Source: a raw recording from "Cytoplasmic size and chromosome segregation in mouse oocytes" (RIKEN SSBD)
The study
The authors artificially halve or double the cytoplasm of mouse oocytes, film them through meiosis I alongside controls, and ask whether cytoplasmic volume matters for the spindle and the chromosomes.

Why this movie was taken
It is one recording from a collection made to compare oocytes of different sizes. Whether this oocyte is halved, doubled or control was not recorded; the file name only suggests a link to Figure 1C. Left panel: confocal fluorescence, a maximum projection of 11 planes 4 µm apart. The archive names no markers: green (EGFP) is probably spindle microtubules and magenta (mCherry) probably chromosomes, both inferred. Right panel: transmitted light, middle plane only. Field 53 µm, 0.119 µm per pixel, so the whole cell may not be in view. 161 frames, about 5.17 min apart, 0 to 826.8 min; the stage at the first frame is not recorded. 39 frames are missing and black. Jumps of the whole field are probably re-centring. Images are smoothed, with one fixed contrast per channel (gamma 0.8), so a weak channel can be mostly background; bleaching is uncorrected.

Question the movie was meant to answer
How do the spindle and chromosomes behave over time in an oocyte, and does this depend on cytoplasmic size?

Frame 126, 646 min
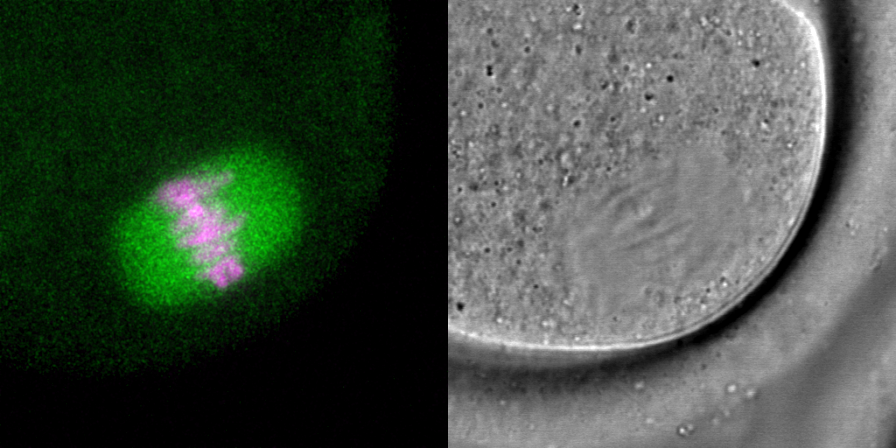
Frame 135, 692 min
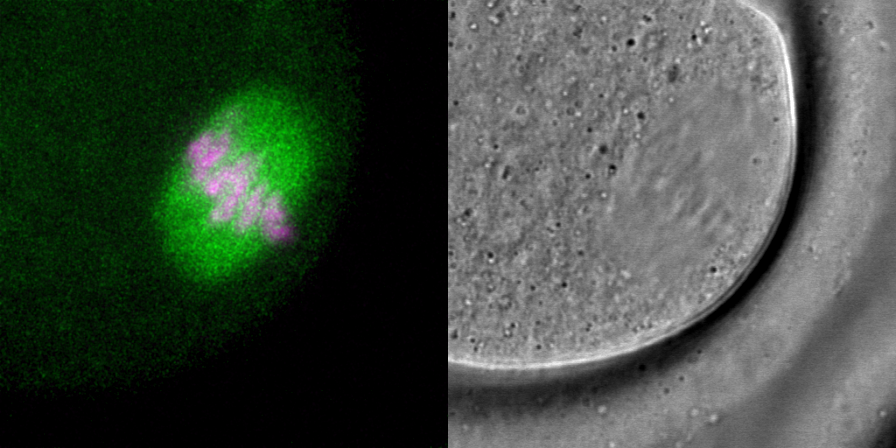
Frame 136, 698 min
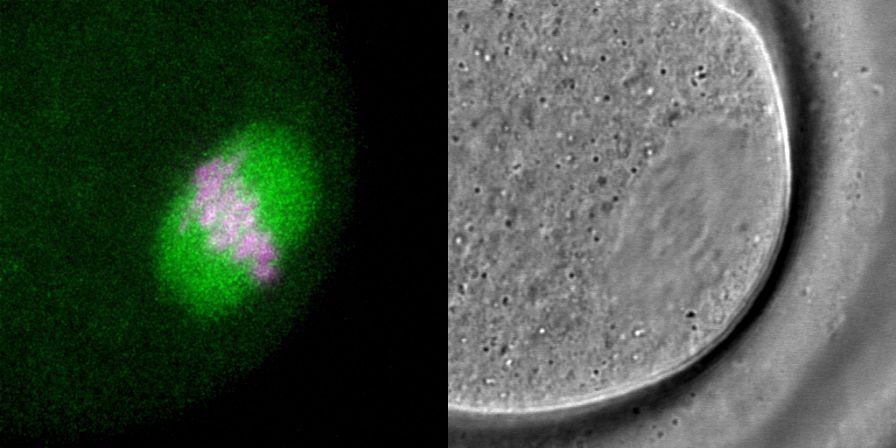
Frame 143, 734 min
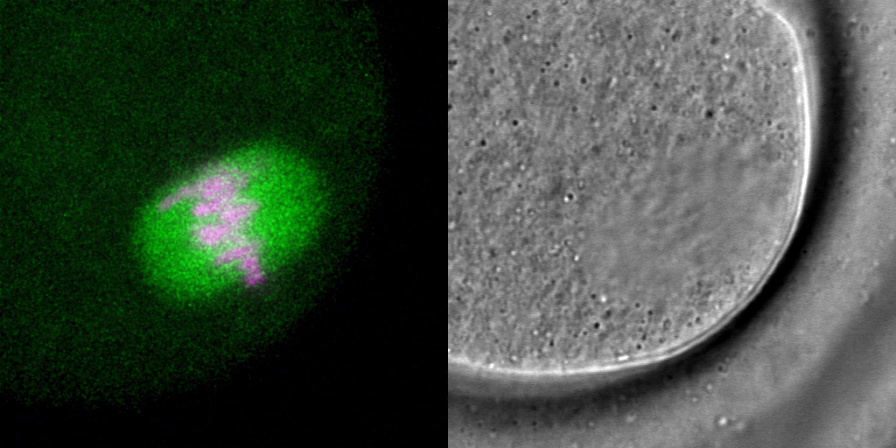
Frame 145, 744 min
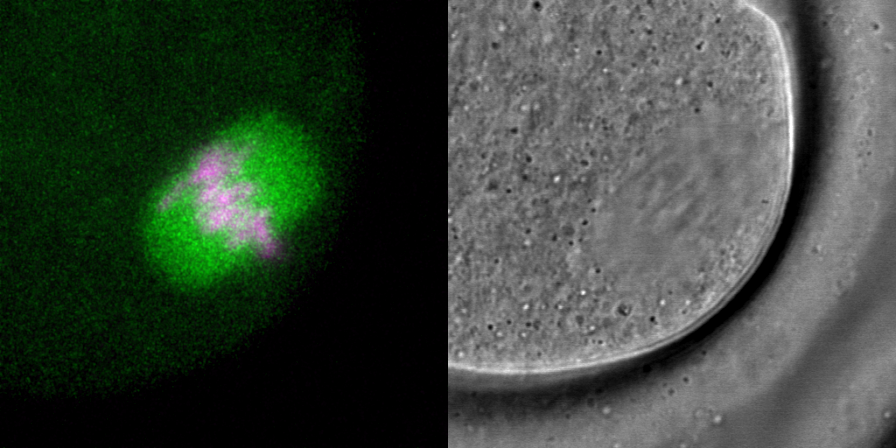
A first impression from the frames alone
One plate end repeatedly carries an over-stretched chromatin strand reaching toward both poles. Seen: thin chromatin arms recur at the same end of the plate for about 180 min. They reach toward one pole at 646, 661, 682, 785, 822 and 827 min, and toward both at about 698, 744 and 754 min. By eye, the tip-to-tip span when both show is roughly 11-14 µm, against 6-7 µm for ordinary bars. At 827 min the strand is thin and ends in a dot, as a pulled kinetochore region would. Established: bioriented bivalents are stretched between opposite poles while cohesion and chiasmata hold. Inference: this could be one bivalent with weak or distal linkage, giving way locally while the rest of the cell stays in metaphase. Two neighbouring chromosomes reaching opposite ways, or a pair of univalents, would look similar. Its recurrence at one location argues against random projection overlap.

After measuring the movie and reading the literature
Long, thin chromosome arm recurs at plate edge
In one mouse egg cell filmed before its first division, a thin chromosome arm sticks out of the same side of the chromosome plate toward one pole in 26 of 27 usable frames, and in 7 of them a matching arm points to the other pole, but the movie cannot show whether this is one stretched chromosome pair or two neighbours.

The test that would settle this, following each chromosome through the original z-planes with labelled kinetochores, cannot be run: only a maximum projection of planes 4 um apart survives. The interpretation therefore stays open.

In meiosis I, homologous chromosomes are pulled toward opposite poles while chiasmata and cohesion hold them together (established). The first reader saw thin chromatin arms recur at one plate end and proposed one bivalent with a weak link giving way.

The arms are real in this one oocyte. From 646 to 827 min an arm toward the upper-right pole stands more than 2 um beyond the plate edge in 26 of 27 usable frames in one half of the plate, and in 0 of 27 in the other. It lies within about 5 degrees of the spindle axis. The claim that it reaches both poles is weaker: an opposite arm of that size is present in 5 of 27 frames, and two arms above a looser limit in 7. Then the tips are 12.3-14.5 um apart, against a typical plate of 7.6 um. A similar straight rod is present in two frames at 595-600 min; whether it is the same chromosome is unknown.

One bivalent or two? The tips are closer sideways than shuffled pairs (p 0.004 to 0.047), but against random positions in that half the result is 0.02, 0.11 or 0.20 depending on threshold. In frames 144-145 the tips are 1.5-3 um apart, and arm heights do not vary together. Projection could therefore make two neighbours look like one strand, although it does not explain the arms themselves. I favour one long, still-linked bivalent, at about even odds.

Giving way is not supported. The span does not grow, no separation is seen, and tips move at most 2.7 um between frames up to 15.5 min apart. The arms are no thinner than one other bar end measured, so width is not evidence of over-stretching.

One of three other movies, L20 from the same day, shows a thin rod of about 12 um in a few frames, without the same persistence. The other two are weak controls.

The nearest paper opened is Sakakibara 2015 (PMC4507009): hyperstretched bivalents above 12 um in aged mouse oocytes, stable for up to 233 min before separating. Its distance is between kinetochores; mine is between projected chromatin tips. Nothing here is established as new. The source abstract does not mention it; the paper, Kyogoku and Kitajima 2017, could not be opened. Cause and any effect of cytoplasmic volume are untested.

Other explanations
1. Two neighbouring bivalents protruding opposite ways, about 0.33. For: opposite arm mostly absent, offsets to 3 um, no covariation of heights. Against: alignment in 131, 140, 147, 157 and the rod at 116-117.
2. A hyperstretched bivalent close to separating, or a separated pair of univalents, about 0.13. For: spans above 12 um, the published threshold, although that is kinetochore distance in 3D and this is chromatin tips in projection; beaded, gapped arms in 139, 141, 161 by eye. Against: tip height changes by at most 2.7 um between usable frames up to 15.5 min apart, and excursions stay within 4.0 um over the whole window, below the published 10 um oscillation. Limits: outline tips were followed, not labelled chromosomes; 9 frames are black; stably aligned univalents would pass.
3. Projection, sampling or display artefact for the arms themselves, about 0.04. For: 4 um planes, spindle rolling, fading in 155 and 158. Against: 26 of 27 in one half and 0 of 27 in the other, at three thresholds. An apparent single long strand made by projection is a different matter and is rival 1.

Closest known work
Nearest: PMC4507009 (passages opened), Sakakibara 2015. Bivalents with homologous kinetochores above 12 um apart are called hyperstretched; their axis can stay along the spindle for up to 233 min, with no H2B signal in the middle, before separating into univalents. Same: length scale, duration, orientation. Different: aged mice, labelled kinetochores in 3D, separation seen. Left as new: nothing established.
PMC3816256 (passages opened): Sgol2 loss increases stretching of bioriented bivalents without lengthening the spindle. Different: mutant.
PMC12457643 (passages opened): ordinary bivalent stretching in metaphase I; all pairs stretch in controls. No single outlier rod in the passages read.
PMC4755749 (abstract only): human bivalents disintegrate precociously. Different species and outcome.

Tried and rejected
- Span growth as a sign of giving way: none.
- Independent pole-to-pole movement: none seen, tip steps at most 2.7 um.
- Alignment of the two tips as proof of one bivalent: depends on the null and threshold (p 0.004 to 0.20). Correlated sideways position: r 0.68, p 0.09, n=7; 0.54 and 0.56 at other thresholds.
- Arm thinness as a sign of stretch: rejected. Two further width readings in a check ran across the merged plate and are unusable.
- Saturation and re-centring as the cause: rejected.
- Bulge measure on L30 and L22: unusable, anaphase and scattered chromosomes fall in the window.
- 'Cortex-side pole' in my first report: withdrawn, not measured.

